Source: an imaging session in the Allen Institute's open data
# A motor cortex neuron that earned water with small flickers and grew active as drinking ended

For 25 minutes, one neuron in a mouse's motor cortex controlled the animal's access to water. The brighter its calcium signal, the faster a spout slid toward the mouth. The mouse was rewarded on 85 of 121 trials, which looks like competent use of a brain-computer interface.

The neuron's activity says otherwise. The spout crept forward largely on small fluctuations and measurement noise, and the cell showed no clear sign of learning to fire on cue. Its clearest link to behaviour came as the mouse finished drinking, when firing could only delay the next trial. Around it, a patch of upper-layer motor cortex responded to the start cue and to licking. Other striking patterns can largely be explained by the reward rule itself or by movement of the brain.

## The circuit and the task

The cells lay 150 µm deep in primary motor cortex, in the upper part of layer 2/3. Neurons there combine thalamic and cortical input and pass it to the deeper layers that project to the brainstem and spinal cord. Earlier work has shown that mice can learn to modulate the calcium signals of chosen cortical neurons for reward (Clancy and colleagues, 2014, Nature Neuroscience).

The mouse was a water-restricted female, five and a half months old. The experimenter picked 37 cells, imaged 58 times a second, and made one of them the "conditioned neuron". The mouse's genetic driver targets excitatory neurons, so these were probably pyramidal cells, but her records name neither the calcium indicator nor the amount of earlier training. The signals were not corrected afterwards for brain motion or for light from the surrounding axons and dendrites, the neuropil.

Each trial began with a brief sound, with the spout 7 mm from its target position. During a response window of up to 10 s, any fluorescence of the conditioned neuron above a fixed level moved the spout forward. Once it arrived, the window closed and a lick released water. Arrival took a median of 6.4 s. A 3 s pause followed, and after a success the neuron also had to stay quiet for 0.2 s before the spout withdrew for the next trial.

Below, percentage rises are changes in fluorescence relative to a cell's resting level. A "large transient" is a peak at least 50% above rest, probably a burst of spikes.

## Most bursts fell outside the window, as the rule itself predicts

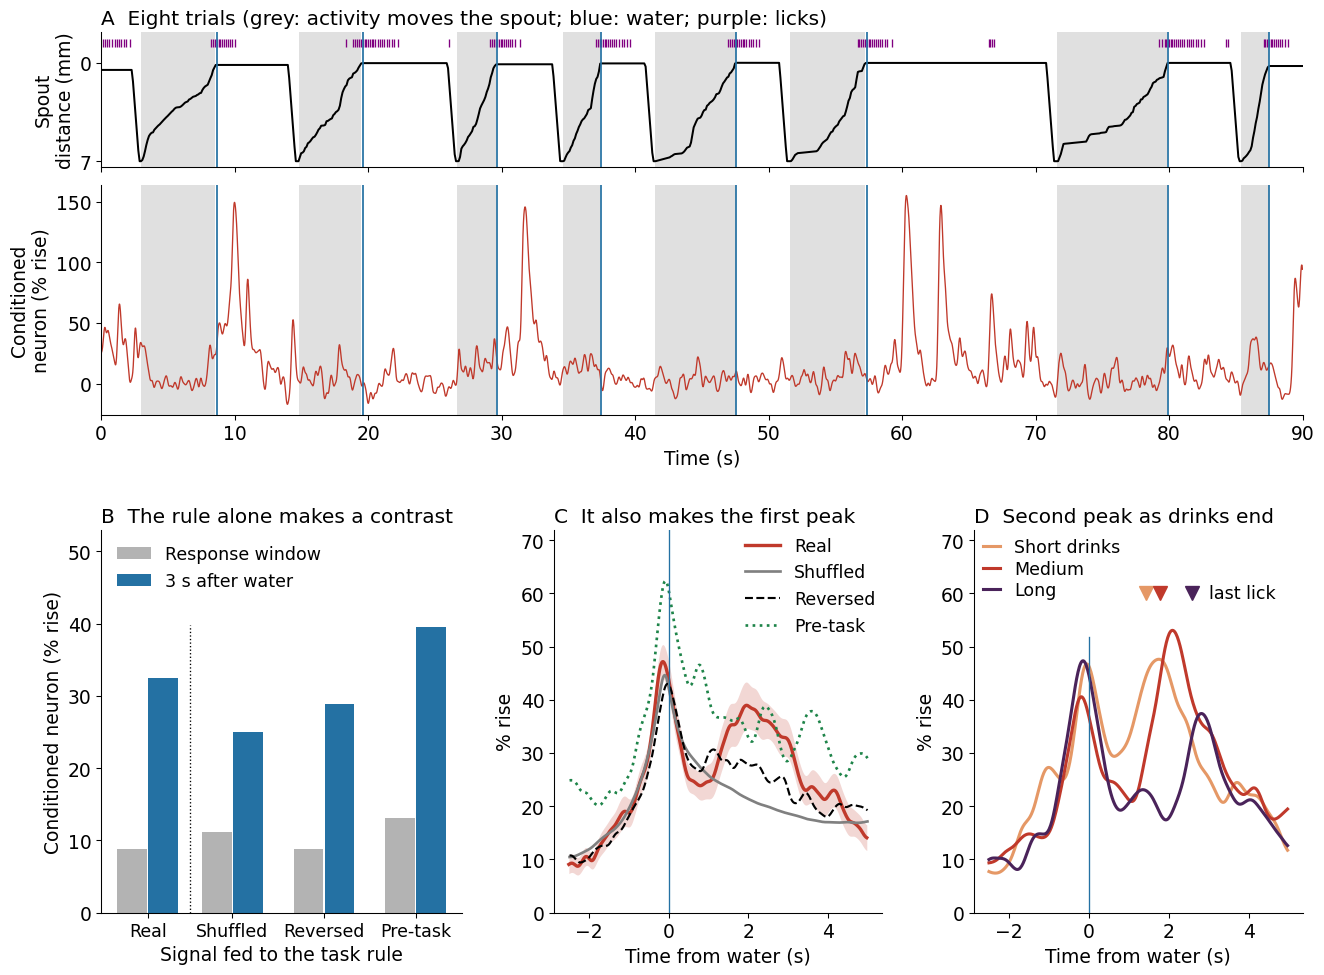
The conditioned neuron was an active cell. It produced 207 large transients, the most in the sample, where the median cell produced 24. Yet the response windows, which filled 58% of the session, contained only 61 of them. Its rate there was 4.2 per minute, against 17.7 per minute in the 3 s after water and 9.1 after a miss. In 103 s recorded before the task, it produced about 15 per minute. Its average fluorescence was 8.8% above rest in the window and 32% after water, a contrast of about 24 points.

This looks like a cell that falls silent just when it is needed, but the task tends to make a neuron with clustered bursts look that way. A quiet spell keeps the window open for up to 10 s. An active spell closes it quickly and spills into the time after water.

Fed through the same rule, the neuron's signal reversed in time gave 3.4 transients per minute in the window and 17 after water, and a contrast of 20 points. Shuffled in 4 s pieces, it gave 14 points. Even its activity from before the task, when there was no cue or reward, gave 26. The contrast therefore does not show that the cell was suppressed during the wait.

The late activity still had a cost. Waiting for the signal to settle added a median of 1.2 s after each reward, and as much as 13 s.

## The neuron became active as drinking ended

Around reward the neuron's average signal had two peaks. It reached 48% just before the water, fell to 23% during steady drinking 0.8 s later, and rose again to 39% at about 1.9 s.

The rule is enough to explain the first peak, because a burst tends to finish a trial. The reversed and shuffled signals peaked at 43% and 45% at the same moment. The cell did also rise by about 20% at the start of 14 dry licking bouts outside the response window, when it could not move the spout (p = 0.02). That rise was no longer significant after discounting the signals shared with the other cells.

The second peak followed the end of licking, which the rule cannot arrange. In short, medium and long drinks the last lick came 1.4, 1.8 and 2.6 s after water, and the peak came at 1.7, 2.0 and 2.7 s. This match was much better than when drink lengths were shuffled between trials (p = 0.0004), and it survived discounting the shared signal (p = 0.009). Large transients alone were not significantly tied to the last lick (p = 0.21), so the evidence rests on the graded signal. Twenty-seven other cells showed a smaller rise at the same moment. No such peak followed dry bouts, though these typically lasted only 0.7 s.

The cell therefore seems to favour the end of a drink, and perhaps its start, over steady licking. That fits the general view that the brainstem generates the licking rhythm while cortex helps to start, steer and stop it. What this cell actually follows could be swallowing or a change of jaw, forelimb or body posture. Only tongue contacts were available to test against.

## Small fluctuations earned most of the water

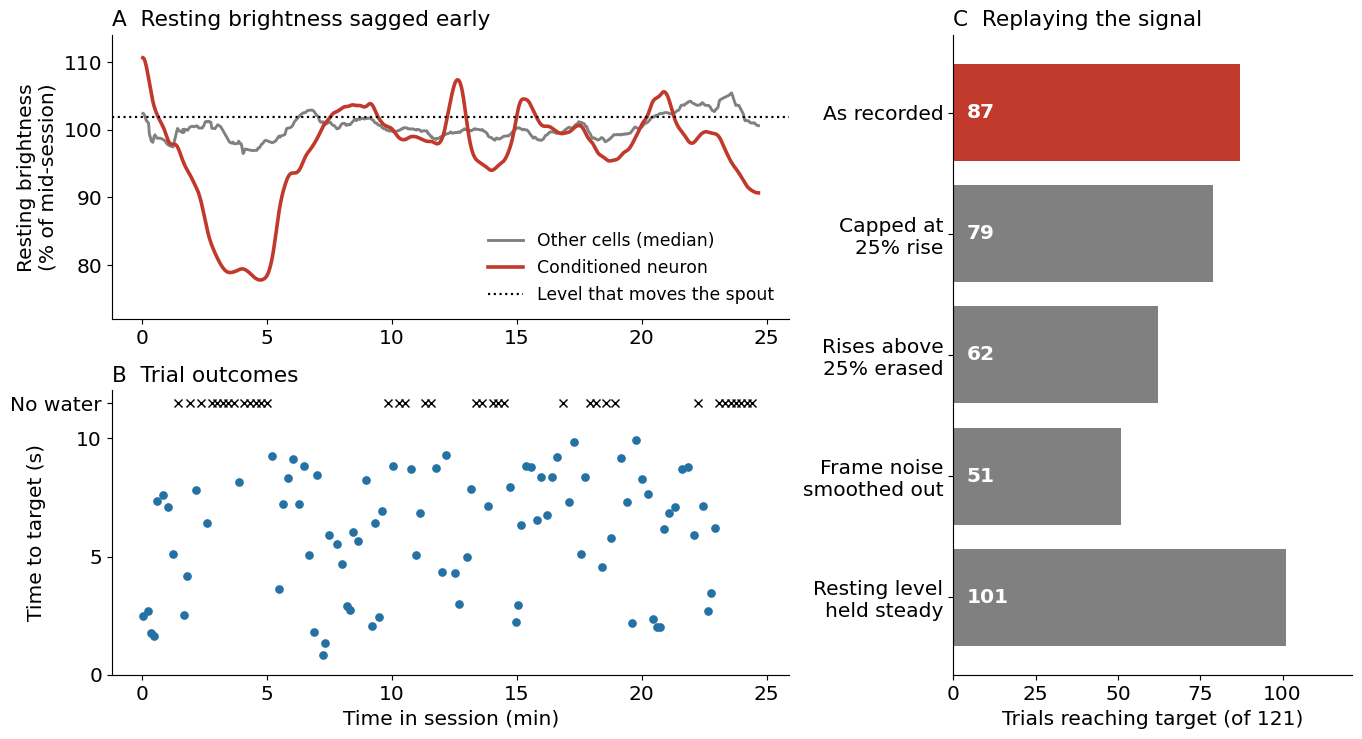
How did the cell win 70% of its trials with so few bursts in the window? Its resting brightness sat almost exactly at the level that moved the spout, and 48% of the image frames in response windows exceeded that level. Upward flickers pushed the spout forward, and downward flickers never pulled it back. Even pure noise therefore produced steady progress, and a small electrical offset supplied about a tenth of the travel.

Replaying the recorded signal through the task's rule reproduced whether the spout arrived on 120 of 121 trials, with 87 arrivals against the real 86. Capping the neuron's rises at 25% still left 79 arrivals, and erasing all rises above 25% left 62. Keeping the transients but smoothing away the frame-to-frame noise left only 51. Bursts did help, since rises above 25% took up a tenth of the window and supplied 40% of the signal above threshold. They were just not needed on most trials. These replays assume that the mouse would have behaved in the same way.

Slow drift mattered too. Between roughly the second and fifth minutes, the neuron's resting brightness sagged by up to 22%, while the typical neighbour dimmed by 4% at most. Only 3 of 15 trials succeeded in that stretch, and success returned just as the experimenter made the spout more sensitive. With the resting level held steady, the replay gave 9 of those 15, and 101 arrivals overall. Across the session, a randomly chosen rewarded trial was preceded by a brighter resting level than an unrewarded one 79% of the time.

The cause of the sag is unresolved. A loss of steady background firing would produce it. But two other cells dimmed about as much, several changed brightness abruptly in the opening minutes, and the image lay about 3 µm to one side of its mid-session position, which points to an optical or mechanical contribution.

## The neuron showed no clear learning

Its mean rise in the response window was 9.6%, 6.8% and 8.5% in successive thirds of the session, with no trend across trials (rank correlation −0.06). The thirds yielded 27, 30 and 28 rewards. Sliding the neuron's signal 5 to 60 s out of register with the trials gave 94 arrivals (95% range 87 to 100). Its real timing was thus no more useful than arbitrary timing.

Some evidence points the other way. The experimenter changed the spout's sensitivity four times, ending at 64% of the starting value, so steady success was achieved on a harder task. At one fixed sensitivity the thirds would have given 25, 33 and 33 arrivals, although the early sag depresses the first figure. Large transients in the window went from 4.1 to 2.4 to 6.1 per minute. That could be the start of learning, but the last seven trials brought no water.

A plausible reason for the lack of change is weak pressure to change. When waiting usually delivers water, a burst adds little to the expected reward, and any reinforcement signal has little to select. This is a guess, and 25 minutes says nothing about learning across days.

## The start cue reached the whole field and never faded

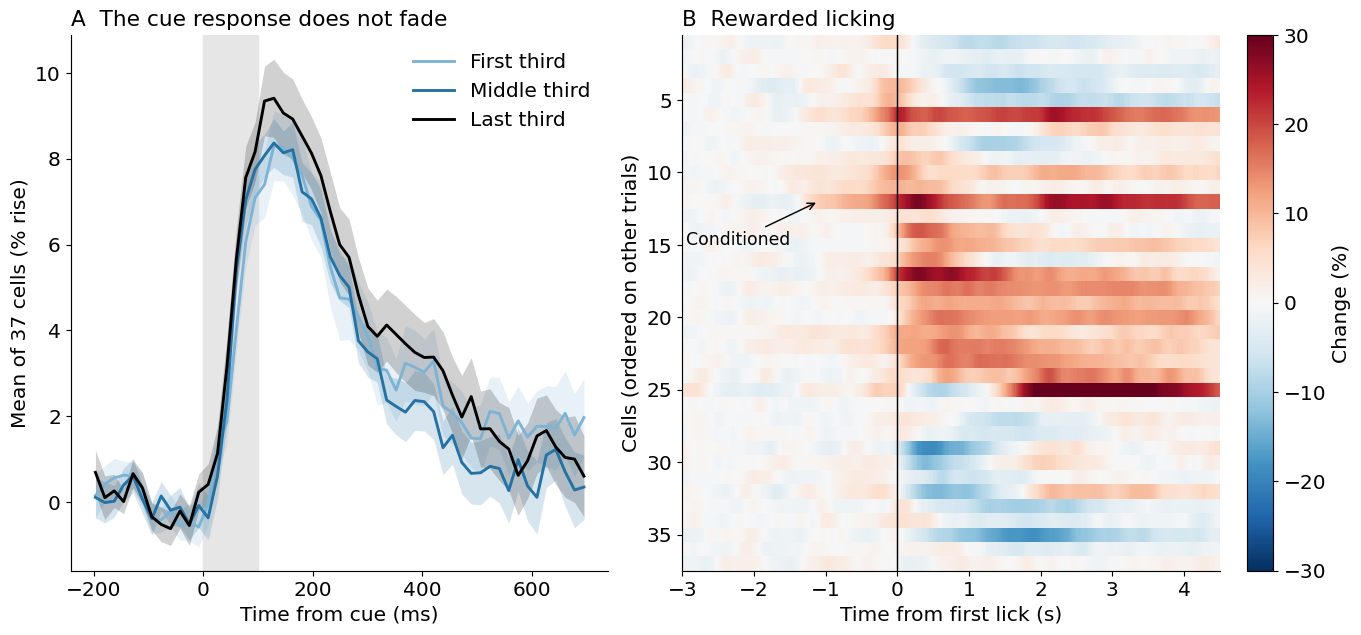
All 37 cells brightened after the cue, by a median of 7%. The field's response was half complete at 50 to 60 ms, peaked near 130 ms and had mostly gone by 400 ms. The spout had stopped withdrawing only 0.1 to 0.2 s before the cue, but the response kept time with the sound as that gap varied.

The response did not adapt, averaging 6.5%, 6.9% and 7.8% across the thirds. Nor did it predict what followed: it was 6.9% before rewarded trials and 7.6% before unrewarded ones (p = 0.62). It persisted at 6.3% through the worst of the early run of failures. The cortex was still registering the start of each trial while the mouse was failing.

Such a uniform response probably includes a large share of neuropil, so it does not mean that every cell spiked. One cell responded by 23%, more than three times the median, and is the best candidate for a cue-driven neuron. The conditioned neuron gave a 9% blip and was back at its pre-cue level a second later.

In mice trained to lick on a sound, the go signal travels from the midbrain through the thalamus and reaches motor cortex in about 20 to 25 ms (Inagaki and colleagues, 2022, Cell). The timing here is compatible with that route, allowing for the slowness of calcium signals. A brief startle or arousal response could also contribute. Either way, a fast timing signal was present that the conditioned neuron did not turn into sustained firing.

## Half the cells brightened with licking, but in no fixed order

On 77 of 85 rewarded trials the tongue made contact before the spout arrived, typically 0.37 s early with 1.1 mm still to go. The mouse also licked on all 11 unrewarded trials in which the spout came within about 1 mm of the target.

At the start of rewarded licking, 19 cells brightened, 6 dimmed and 12 showed no reliable change. Water was not needed to start this pattern. In 23 dry bouts, the sizes of the initial responses across cells closely matched those in rewarded bouts (correlation 0.89).

Among the 21 cells whose average rose by more than 8% around a rewarded bout, ten were halfway up 0.3 to 0.6 s before the first contact. Nine more rose within 0.2 s of contact, and two followed at 0.5 and 1.7 s. This order repeated across alternate trials (rank correlation 0.91), but it is weak evidence for a chain of neurons firing in turn. It did not recur in dry bouts (−0.11), and it partly followed how each cell's brightness changed when the brain shifted in depth (−0.69). The conditioned neuron's own lead of 0.5 s is what the rule alone produces, since its activity brings the spout into reach.

The early rise also depended on an approaching spout. The field was halfway up 0.36 s before contact on rewarded trials, but 0.05 s after contact in the 14 bouts at a stationary spout. The leading cells may therefore follow the sensed approach, or licks that fell short and went undetected.

Drinks shortened from 2.9 s in the first third of rewards to 2.1 s in the last, perhaps as thirst eased. In the final minute and a half, when the mouse collected no water, two cells became 49% and 27% brighter than in mid-session. That single episode hints at a change of state, though the image had also drifted by about 2 µm.

## An apparent push-pull circuit was probably moving tissue

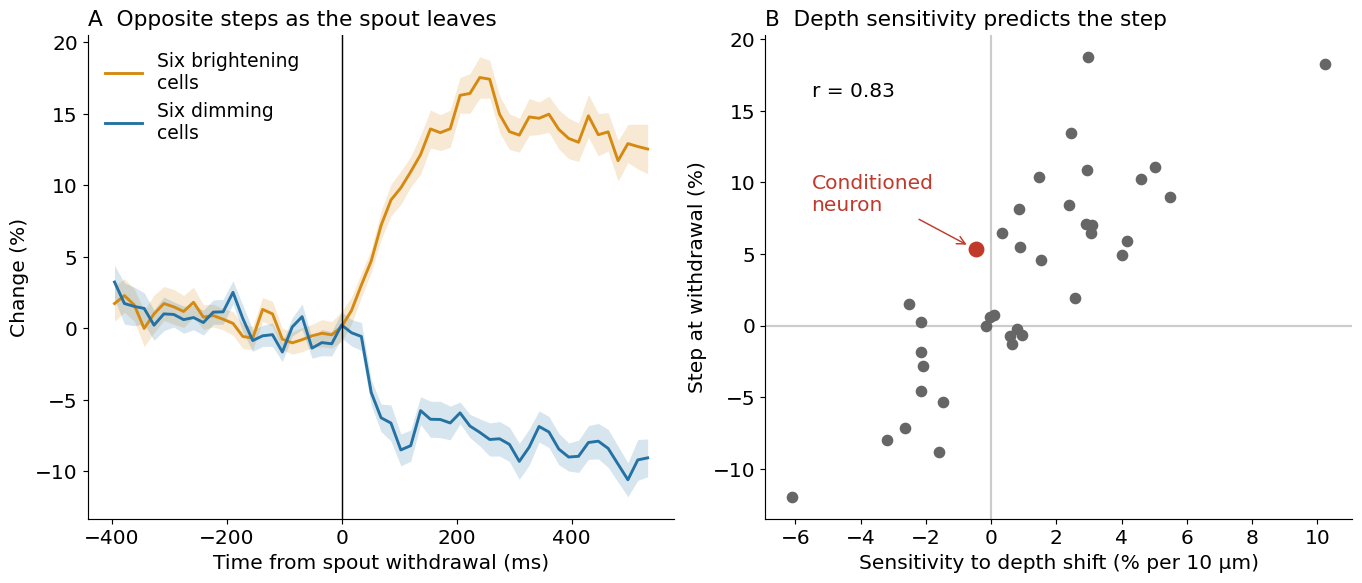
When the spout withdrew after a reward, 19 cells abruptly brightened and 7 dimmed, in steps ranging from −12% to +19%. Several of the same cells had stepped the opposite way when licking began. This resembles two neural populations inhibiting each other, one for engaging with the spout and one for letting go.

Movement of the brain is the better explanation. Cells differ in whether a small shift in depth brings them into or out of focus. That sensitivity, measured away from licking and withdrawal, predicted each cell's step with a correlation of 0.83, higher than in any of 1,000 shuffles. The dimming was also nearly complete within 100 ms, whereas the conditioned neuron's transients needed 200 to 300 ms to fall halfway. The microscope's noisy depth estimate moved in the predicted direction, but by only about 3 µm, so it accounts for the pattern of the steps better than for their size.

The step depended on where the spout had been. After unrewarded trials it was 59% of its usual size if the spout had come within about 1 mm, and absent if it had stopped more than 2 mm short. One guess is that the mouse holds its jaw or face in a ready posture while the spout is near and releases it as the spout leaves, displacing the brain slightly.

The depth estimate also shifted by about 6 µm during drinking. Sensitivity to motion accounted for 63% of the differences between cells in mid-drink, but only 17% at lick onset and 6% at the cue. This undermines one tempting result. Seventeen cells were dimmer during rewarded than during dry licking, and layer 2/3 of motor cortex is known to signal success and failure (Levy and colleagues, 2020, Neuron). Here, though, the difference followed depth sensitivity (correlation −0.74), so it cannot be claimed as an outcome signal.

The conditioned neuron was almost insensitive to depth. Its large transients, which typically reached 89%, were far bigger than any of the motion steps.

## What the session adds up to

In this one mouse, upper-layer motor cortex gave a fast, unfading response to the cue and brightened again as licking began and as drinking ended. The conditioned neuron shared in all three responses, and showed no clear move toward the period in which it was paid to fire. Its apparent silence in that period can largely be explained by a rule that closed the window soon after it became active.

One guess is that what a neuron can be taught depends both on its existing place in behaviour and on how much its firing improves the odds of reward. Raising the spout's threshold clear of the noise would test that idea. The neuron would then have to burst on most trials, perhaps by the mouse repeating whatever movement ends a drink, or rewards would become much rarer.

